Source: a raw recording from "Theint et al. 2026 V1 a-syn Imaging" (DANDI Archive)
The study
Alpha-synuclein aggregates form in cortical neurons in Lewy body dementias. The authors inject primary visual cortex (V1) of Thy1-jRGECO1a mice with alpha-synuclein pre-formed fibrils, which seed aggregates, or a control solution, then image the awake mice through a cranial window over the following months.

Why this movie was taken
It is one of many recordings collected to compare spontaneous and visually evoked activity. Awake, head-fixed mouse 329, 4 months after injection (fibrils or control not stated), upper layers of V1, 70 µm deep, black screen, no visual stimulus. Two-photon imaging of the red calcium indicator jRGECO1a, brighter when neurons and their processes fire; aggregates are not reported. Left: fluorescence. Right: the same field as rise above each pixel's 30th percentile in this clip, black 0% to white +71%; faint flickering grain is photon noise. Pixels 1.1 µm. The clip is 59.6 s, 150 frames 0.4 s apart, each averaging 4 raw frames (10 per second), from raw frames 1563-2162 of 3000. Frames are rigidly aligned and smoothed; motion in depth remains, bleaching is uncorrected, brief events are blurred. The clip was not chosen for its content and may be uneventful.

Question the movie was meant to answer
Which cells or processes change in calcium signal without a visual stimulus, when, how often, and singly or together?

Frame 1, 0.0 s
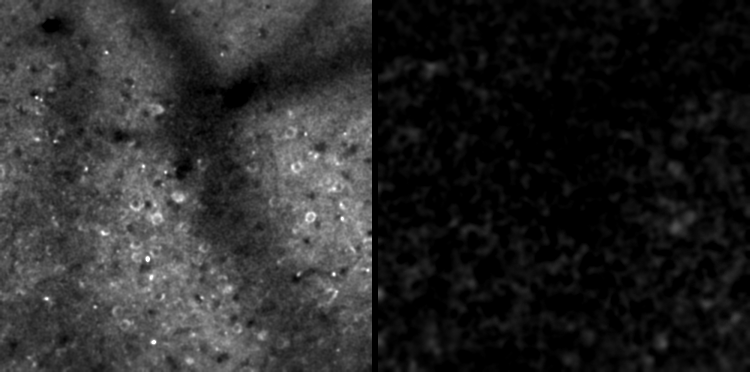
The tissue is the shallow cortex of V1, around the border of layers 1 and 2, where the tuft dendrites of deeper pyramidal neurons mingle with axons and the first layer 2 cell bodies. The Thy1 promoter drives jRGECO1a mainly in excitatory neurons. Somata appear as rings because the indicator fills the cytoplasm and is largely kept out of the nucleus, while unresolved dendrites and axons give the hazy neuropil between them. A branching surface vessel probably casts the broad forked shadow, since blood absorbs light and carries no indicator. The compact, very bright puncta are probably indicator accumulated in lysosomes, which is known for jRGECO1a and responds poorly to calcium (PMC4846379), so brightness alone does not mean firing.

When a neuron spikes, calcium enters through voltage-gated channels and jRGECO1a brightens quickly, then fades fast: the half-decay in V1 of Thy1 lines is about 0.11-0.18 s (PMC6181368). A short burst can therefore be over within one or two frames here. With a black screen, such events should reflect mostly recurrent and brain-state-dependent input, and the recording asks which cells fire and whether they fire together.

At this moment the network is nearly quiet. Two ring-shaped somata beside the vessel shadow, and a patch next to one of them, sit slightly above baseline, perhaps from weak or decaying activity. Most other signal is at the noise level.

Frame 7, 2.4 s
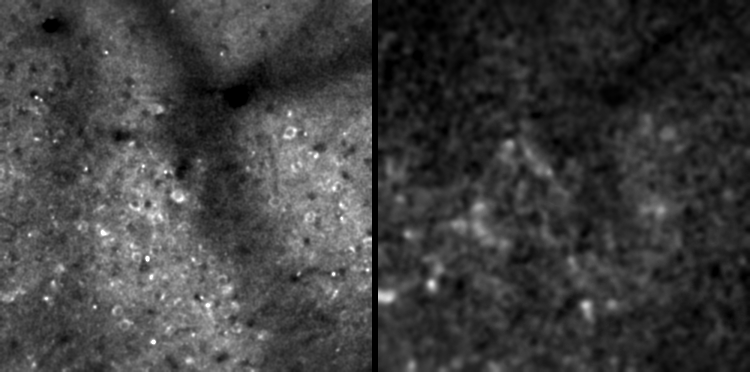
Individual neurons or processes show sparse, separate calcium rises, then the whole neuropil brightens at once. A few small bodies near the margins rise at 0.4 s, and a different one stands out at 0.8 s. From 1.6 to 2.0 s one compact body toward the near-left corner rises sharply to the top of the scale, then is nearly gone by 2.4 s. Its fast onset and short duration fit a spike burst in a soma or a process crossing the plane. Two bodies nearer the corner lift weakly at 2.0 s.

At 2.4 s the neuropil gains about 12% within one frame, and several somata and processes brighten with it, including an oblique streak along the vessel shadow. The resting rings and the inactive puncta stand out from their surroundings about as much as before, so the cells have not left the plane; some rings merely look fainter against brighter neuropil. Shared activity in axons and dendrites fits better than a depth shift. In mouse V1, neuropil calcium sums many such processes and is coherent over at least 200 µm (PMC5519560). Movement or arousal may drive it, but neither is reported here.

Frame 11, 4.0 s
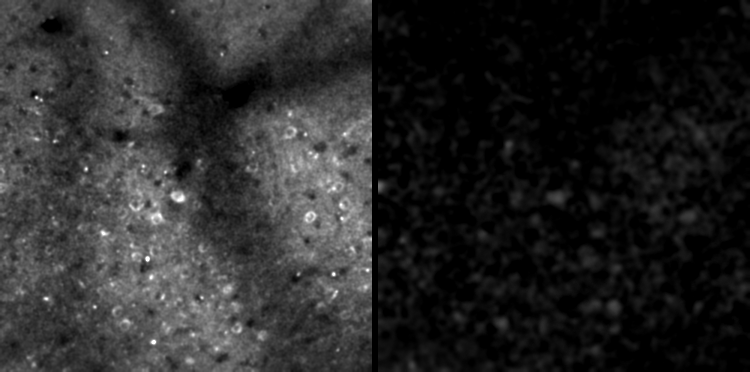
One layer 2 neuron probably fires a burst on its own while the wider rise collapses. The ring-shaped soma in the near-left part of the field, well away from the vessel, lifts slightly at 2.8 s, peaks sharply at 3.2 s, then falls through 3.6 s to near baseline at 4.0 s. It remains recognisable as a ring before and after, so the fast rise and slower decay suggest calcium entry during spikes, then clearance and indicator unbinding, better than a cell passing through focus.

A compact structure beside the vessel shadow, already raised at 2.4 s, peaks at 2.8 s at nearly the top of the scale and fades over the next second. It outlasts the neuropil rise with its own time course, so calcium entry in a small soma or process is likely.

The neuropil has more than halved by 2.8 s, partly recovers at 3.2 s and is back near baseline at 4.0 s, as brief shared activity read by a fast indicator would do. Rings that looked faint at 2.4 s are clear again because the haze around them has fallen. The bright soma by the vessel is left only slightly raised.

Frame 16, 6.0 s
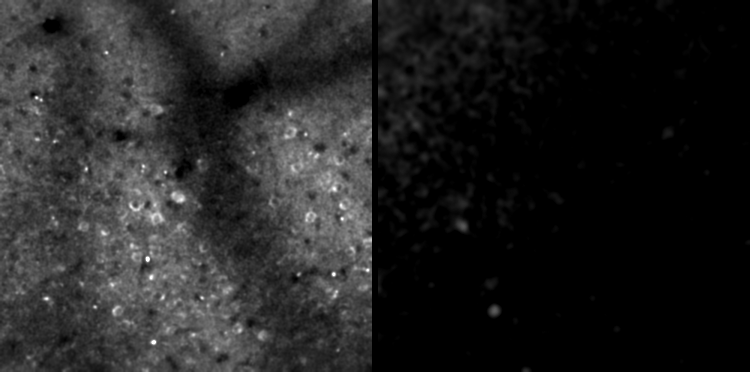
A loose group of layer 2 neurons probably fires together within a second, in the half of the field farthest from the vessel fork. An elongated process or cell edge near the near-left corner rises first, at 4.4 s. By 4.8 s several somata are up, most of them scattered singly, and the surrounding neuropil rises with them until 5.2 s. The body that burst at 1.6 s is one of them, and the two that lifted beside it at 2.0 s rise again at 4.4 and 4.8 s, the first hint of a repeating set. Timing differs between cells: some peak at 4.8 s and are already fading at 5.2 s, when others first appear. One ring-shaped soma climbs from 4.8 s, peaks at 5.2 s, stays bright at 5.6 s and nearly decays by 6.0 s. It keeps its ring and place throughout, so spike-driven calcium entry is the likely cause.

The shared rise suggests common recurrent or arousal-related input. At 6.0 s the neuropil falls by about 10% in one frame, below baseline almost everywhere except a slight rise in the far-left corner. Resting rings keep their contrast through this, so the neuropil activity itself has probably ceased.

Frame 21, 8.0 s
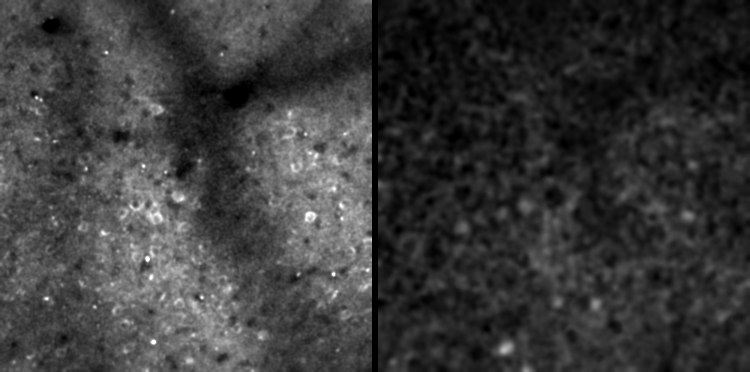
Separate neurons and processes probably fire briefly before the neuropil becomes active again. Across the vessel shadow, a compact structure rises at 6.4 s and is gone by 6.8 s, whereas its neighbour stays weakly up through both, so the two need not share one spike burst. Several small bodies on the other side of the shadow are up at 6.8 s, and most have faded by 7.2 s.

A thin neurite then brightens near the far-left margin at 7.2 s, with a nearby soma. At 7.6 s the neurite is dimmer but a compact spot at the margin, in line with it, reaches the top of the scale; both have faded by 8.0 s. Calcium entry into an active dendrite, followed by firing in the cell at the margin, would fit, though the link between them is not visible.

The neuropil rises slowly outward from one corner between 6.0 and 7.6 s, then lifts by about 9% across the whole field in one frame at 8.0 s, when a body near the close margin also fires. Rings and puncta keep their contrast, so renewed axonal and dendritic activity explains this better than tilt or drift.

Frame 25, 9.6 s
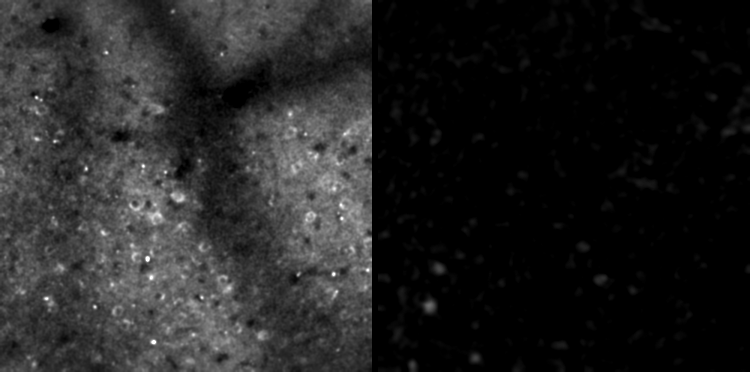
Several layer 2 neurons or processes probably fire in two brief, separate sets. At 8.4 s a compact structure beside the bright soma by the vessel rises abruptly, together with a second one farther from the vessel fork that was already slightly raised at 8.0 s. Another near the close margin has been up since 8.0 s. All are much dimmer in the same places at 8.8 s and gone by 9.2 s, as expected when calcium is cleared after a short burst.

At 9.2 s a different, loose group rises within one frame: four small bodies toward the near-left corner, plus a weaker one across the field. Three of the four also rose between 4.4 and 4.8 s, and the same three had been raised at 2.0 s. This recurrence makes a set of neurons with common input more likely than a chance coincidence. Most of the corner group leave faint residues at 9.6 s.

The neuropil drops at 8.8 s, partly recovers, then falls below baseline over most of the field at 9.6 s. Resting rings do not fade with it, so this looks like the end of shared neuropil activity, and the quick decay of the cells suits the fast indicator.

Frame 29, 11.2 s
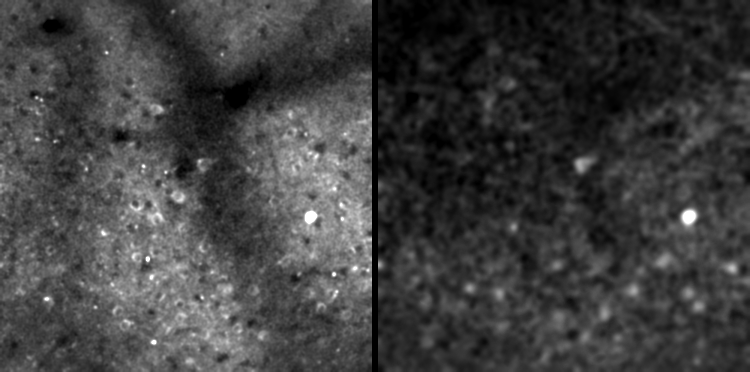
One layer 2 neuron across the vessel shadow probably fires an intense burst, the clearest single-cell event so far. Its ring-shaped soma is near baseline at 10.4 s, rises alone at 10.8 s while the surrounding neuropil is low, and reaches the top of the scale by 11.2 s. A growing rise in a fixed, already visible soma suggests calcium accumulating over successive spikes. The ring looks filled, which may reflect display saturation or out-of-focus cytoplasm rather than nuclear calcium.

Before that, a loose group rises at 10.0 s: two members of the 9.2 s corner set fire again strongly, joined by other bodies, including the soma that burst at 5.2 s. Most fade by 10.4 s. The two had dropped almost to baseline at 9.6 s while the plane stayed put, so this is a second burst of the same cells rather than one event interrupted.

At 11.2 s the neuropil rises by about 15% in one frame and many small bodies brighten with it, together with a soma beside the vessel. Resting rings keep their contrast, so a field-wide volley of activity probably coincides with the burst neuron's peak.

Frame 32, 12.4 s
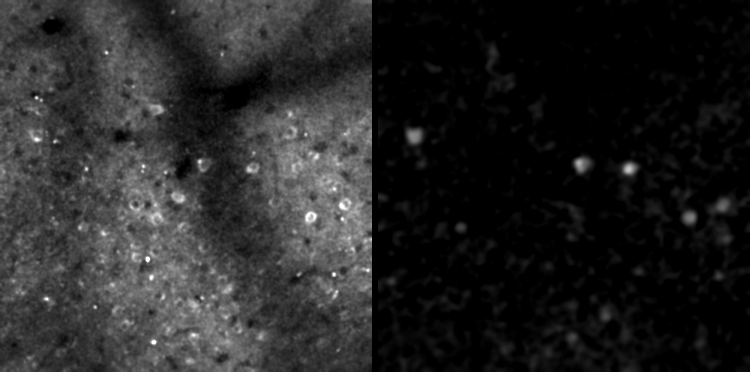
A second layer 2 neuron, near the margin far from the vessel, probably fires an intense burst just after the first. It had lifted weakly at 10.4 s, is near baseline at 11.2 s, reaches the top of the scale at 11.6 s, holds there at 12.0 s and is partly decayed by 12.4 s. It outlasts large swings in the neuropil, so spike-driven calcium entry is the likely cause.

The first burst neuron, across the vessel shadow, is down to about two-thirds of its peak at 11.6 s, holds there at 12.0 s and decays further at 12.4 s, so some spiking probably continues. The soma beside the vessel falls at 11.6 s, then climbs again through 12.0 and 12.4 s, which fits repeated bursts.

The neuropil reaches its highest level so far at 11.6 s. A loose oblique row of small bodies and several others toward the close margin peak with it and mostly fade by 12.0 s. Three of these bodies also rose together around 8.4 s, so shared input probably recruits some of the same cells again. At 12.4 s the neuropil is back at baseline, and a soma across the vessel shadow that had risen weakly at 8.8 s brightens abruptly, probably firing on its own.

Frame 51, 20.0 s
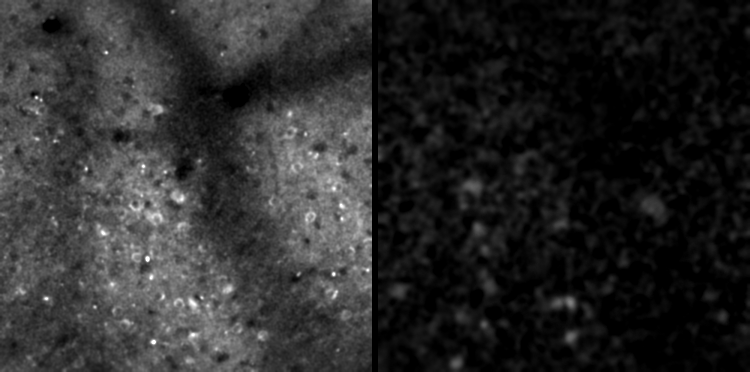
Layer 2 neurons keep firing mostly in brief, separate bursts, and some cells seen earlier fire again. All of the cells raised at 12.4 s are near baseline by 13.6 s; their rings beside and across the vessel shadow dim to a weak but persistent outline, as expected when a transient ends.

Different cells then take turns. A soma beside one of the brightest rings reaches the top of the scale at 13.2 s and is joined by a weaker neighbour at 13.6 s; another near the close margin rises at 14.8 s. At 15.6 and 16.0 s the near-left soma that burst at 3.2 s fires again, together with the compact structure by the vessel that was active at 2.8 s, while a short process near the vessel stays weakly raised from 15.2 to 16.0 s. At 16.4 s a small body near the close margin bursts, and a ring nearer the corner follows at 17.6 s.

At 18.8 s several bodies rise with a field-wide neuropil lift, which fits shared input. One small structure stays raised almost continuously from about 15 to 20 s, far outlasting a single transient, so it probably keeps firing at a low rate.

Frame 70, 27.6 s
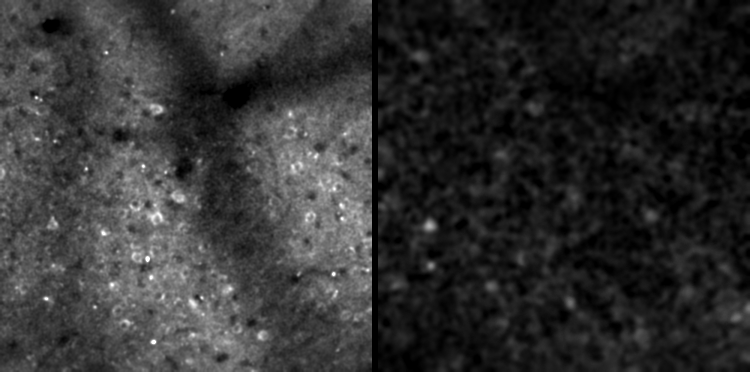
Single layer 2 neurons keep taking turns, several firing to the top of the scale, and some for a second or third time. The near-left soma active at 3.2 and 16.0 s fires twice more, at 22.8 s and more strongly at 24.8 s. A soma away from the vessel bursts at 25.2 s and a body at the close margin at 25.6 s, with a ring near it.

The best-resolved burst follows in a ring-shaped soma beside the bright soma by the vessel. It is near baseline at 25.6 s, rising at 26.0 s, at the top of the scale at 26.4 s and nearly a resting ring by 27.2 s. A short process leading from it also brightens, probably a proximal dendrite sharing the spike-driven calcium entry.

Also at 26.4 s, a body with a curved neurite rises near the far corner and dims over the next frames. Its overlap with the burst could be chance. Other cells rise alone: one beside the vessel shadow at 21.2 s, also active at 18.8 s, and the compact structure close to the vessel at 24.0 s, when the neuropil is below baseline. A different small soma is up at 27.6 s. Repeated firing in fixed places argues for real activity.

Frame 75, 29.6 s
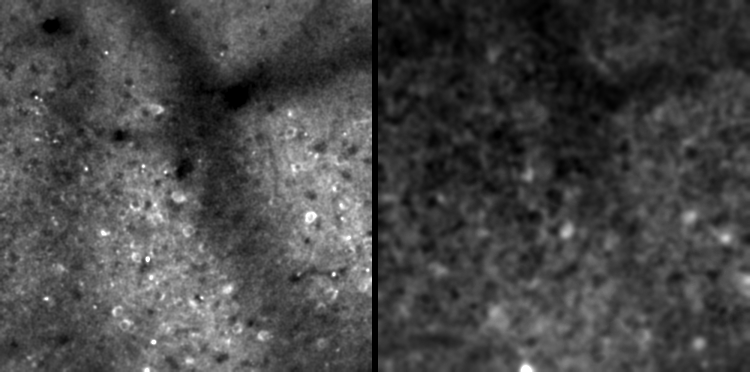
Two layer 2 neurons probably fire intense bursts one after the other. The first, a ring-shaped soma beside a bright punctum, jumps from near baseline at 28.0 s to the top of the scale at 28.4 s. It is roughly halved at 28.8 s and only a residue remains at 29.2 s, the quick fall expected of jRGECO1a in these mice. The second, across the vessel shadow, is already rising at 28.4 s, peaks at 28.8 s and is weak by 29.6 s. Their rises overlap, but one pairing cannot show they are coupled.

At 28.8 s about eleven bodies rise together with the neuropil, including a loose row near the close margin, and most are gone by 29.2 s. That is more than usually coincides by chance among cells firing at these rates, so a brief shared input is likely. The far-left neurite active at 7.2 s lights up at 28.4 s, and the margin spot in line with it peaks one frame later, the same order as before.

At 29.6 s the neuropil rises again, mostly away from the vessel fork, and a body at the field edge flares to the top of the scale, probably a burst.

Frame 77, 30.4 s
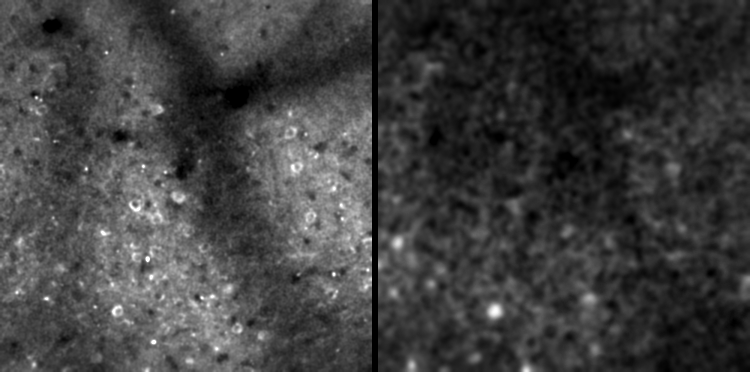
One layer 2 neuron, in the near-left part of the field away from the vessel, probably fires a burst at 30.4 s. Its ring-shaped soma, the one that was bright at 5.2-5.6 s, is visible near baseline at 29.6 and 30.0 s, then rises within one frame almost to the top of the scale. Spike-driven calcium entry fits, in a cell now firing for at least the second time. Several small bodies toward the same margin, and one across the field, lift more weakly with it; shared input is possible but untested.

The neuropil falls from its high level to just above baseline at 30.0 s and rises again across the field at 30.4 s. Resting rings keep their contrast through both steps, so two brief rounds of shared axonal and dendritic activity fit better than movement in depth.

The body at the field edge stays at the top of the scale through the drop at 30.0 s and is still raised at 30.4 s. It does not follow the neuropil, so it is probably a neuron firing over more than half a second.

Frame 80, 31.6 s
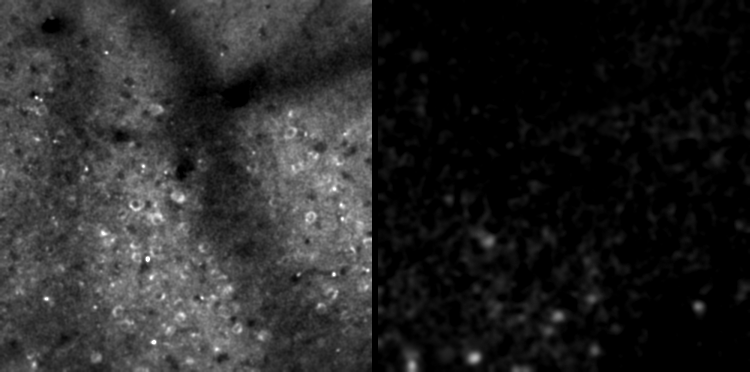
The burst neuron at 30.4 s now behaves like a cell clearing calcium. Its near-left soma is still clearly raised at 30.8 s, close to baseline by 31.2 s, and its ring persists, which strengthens the spike-burst reading.

Other layer 2 neurons then take turns. A soma near the close margin is up only at 30.8 s. One across the vessel shadow rises from baseline within one frame at 31.2 s and is partly decayed at 31.6 s, still recognisable as a ring; it probably fires a short burst while the neuropil around it is low. Two bodies near the close margin rise at 31.6 s, both members of the corner set that fired together at 9.2 s, here without the third.

In the far-left corner, a compact body and a thin curved neurite brighten together at 30.8 s and leave only a trace at 31.2 s. The same pair lit up at 26.4 s, so a spiking cell sharing calcium with its process is the likely explanation.

The neuropil sinks progressively, to baseline or below over about half the field by 31.6 s, as shared activity fades.

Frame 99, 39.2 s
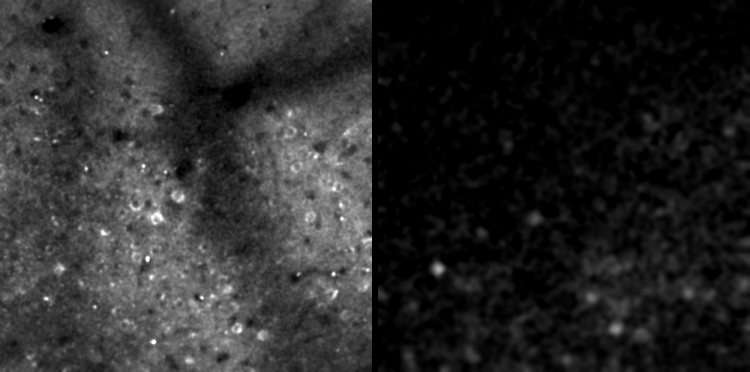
Several layer 2 neurons fire repeatedly within a few seconds instead of simply taking turns. At 33.2 s a soma beside the brightest rings brightens with a branching process, as a small body near the close margin and a soma across the vessel shadow rise. The latter stays up to about 34.0 s and fires again, at least as strongly, at 37.6 s. In the near-left corner, an elongated body raised at 31.6 s reaches the top of the scale at 34.0 s with dimmer neighbours and a local haze. Shared input or spread of calcium signal through processes could explain the cluster.

A small body at the near-left margin bursts at 35.6 s. At 36.0 s the soma that burst at 26.4 s fires again, its process brightening with it, as two bodies near the close margin also peak. A body at the margin beyond the vessel is raised for much of 32.4-38.0 s, with dips, so it probably fires again and again.

At 39.2 s the corner body that was so active in the first ten seconds brightens alone against low neuropil, probably a burst. The neuropil itself stays low throughout, with only small regional lifts.

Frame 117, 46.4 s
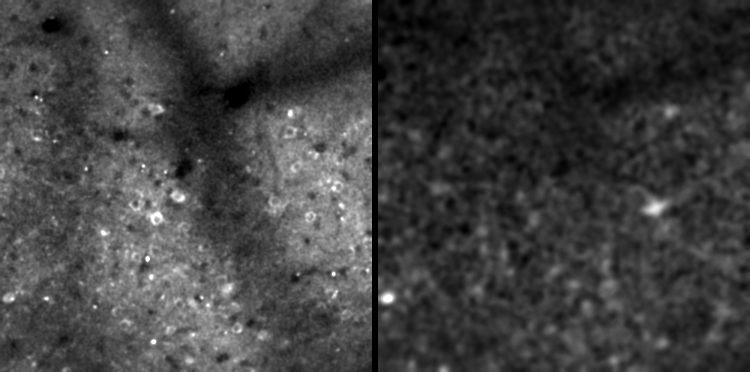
Single layer 2 neurons keep firing strong bursts, mostly different cells each time. One across the vessel shadow bursts at 40.0 s, a body at the far-left margin at 40.4-40.8 s and a soma away from the vessel at 40.8 s. A compact cell across the shadow, near the vessel fork, peaks at 41.2 s. The clearest is the ring-shaped soma that also burst at 26.4 and 36.0 s. It starts at 41.2 s, is at the top of the scale at 41.6 and 42.0 s with a forked process leading from it, and has largely decayed by 42.8 s. The processes are probably proximal dendrites sharing calcium entry, perhaps through back-propagating spikes.

Three scattered bodies flare together at 42.8 s, another soma at 43.6-44.0 s and one across the shadow at 45.2 s, all against low neuropil. Also at 45.2 s, a branched neurite near the vessel brightens without an obvious strong soma, perhaps from local dendritic activity.

A cell at the near-left margin is raised at 42.8 s, down at 44.0 and 45.2 s, then up again at 46.4 s, probably firing twice. With the field-wide neuropil rise at 46.4 s, the soma across the shadow that burst at 28.8 s fires again with a process.

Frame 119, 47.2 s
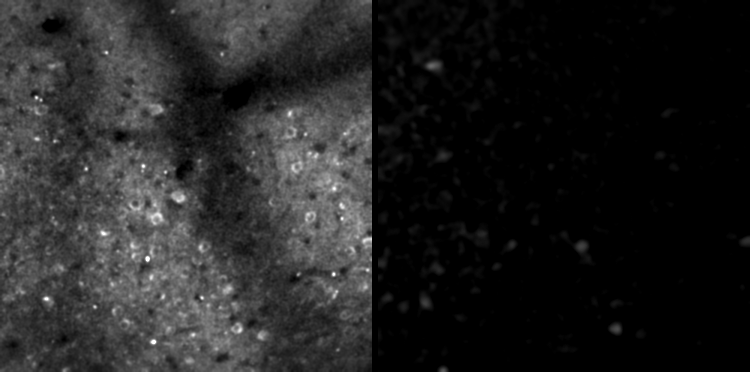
The two strongest rises at 46.4 s fade as calcium transients should. The soma with a process across the vessel shadow is less than half as bright at 46.8 s and back at baseline by 47.2 s, in two steps. The near-left margin cell is still high at 46.8 s and nearly down by 47.2 s, so it decays on its own time course and probably did fire twice.

Smaller events overlap this. A compact body toward the left margin and a neighbour of the near-left cell rise together at 46.8 s and leave weak residues, as brief calcium transients would. An elongated body in the far-left part stays modestly raised through 47.2 s.

The neuropil falls in step, and by 47.2 s it is below baseline over most of the field, least so on the left. Resting rings and puncta keep their contrast as it falls, so the shared axonal and dendritic activity has probably ended within a second; the tissue need not have moved. A persistent ring near the close margin remains modestly raised, so weak spiking there is plausible.

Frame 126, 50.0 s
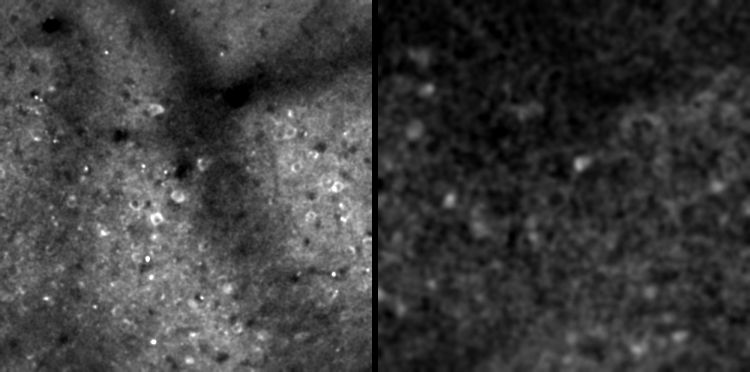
The layer 2 neuron near the close margin, whose modest rise at 47.2 s suggested weak spiking, now probably fires an intense burst. Its soma stays slightly raised at 47.6 s, is at the top of the scale at 48.0 and 48.4 s, is half decayed at 48.8 s and at rest by 49.2 s. Its fixed place and abrupt rise favour spike-driven calcium entry.

Another soma some 45 µm away then flares at 48.8 s and is mostly faded at 49.2 s. One such sequence cannot show that the first cell drove it. Across the vessel shadow, a forked process brightens at 48.8 s and is still up at 49.2 s, after the neuropil around it has fallen, so it is probably a dendrite with its own calcium entry.

The soma beside the shadow that was active at 11.2-12.4 s is up at 48.8 and 49.2 s, down at 49.6 s and brighter again at 50.0 s. Its ring persists at rest, so repeated bursts explain this better than movement. The neuropil lifts widely from 49.6 to 50.0 s, another round of shared activity.

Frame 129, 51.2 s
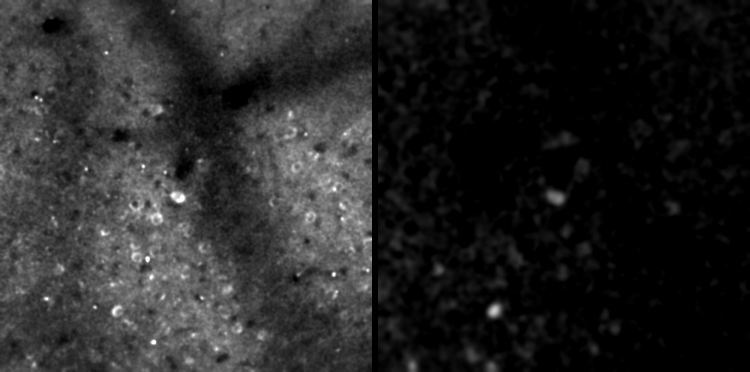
Several layer 2 neurons probably fire within about a second. The soma beside the vessel shadow that was climbing at 50.0 s reaches the top of the scale at 50.4 s and halves by 50.8 s, a clear burst. The bright soma by the vessel, hardly active until now, is near baseline at 50.4 s, brightens at 50.8 s and stays raised at 51.2 s although the neuropil is falling. Its ring is a fixed landmark, so calcium entry during spikes fits best. An oblique neurite nearby also rises at 50.8 s and fades by 51.2 s, but no link to this soma is visible.

The near-left soma that burst at 30.4 s climbs from 50.8 to 51.2 s, also against falling neuropil, and probably bursts again. Two bodies at the close margin peak at 50.8 s and dim together, which could be shared input; one belongs to the corner set active at 9.2 s. Across the shadow, the forked process is up again from 50.4 to 50.8 s.

By 51.2 s the neuropil is at or below baseline over about half the field, mostly beyond the shadow, and weakly raised on the left.

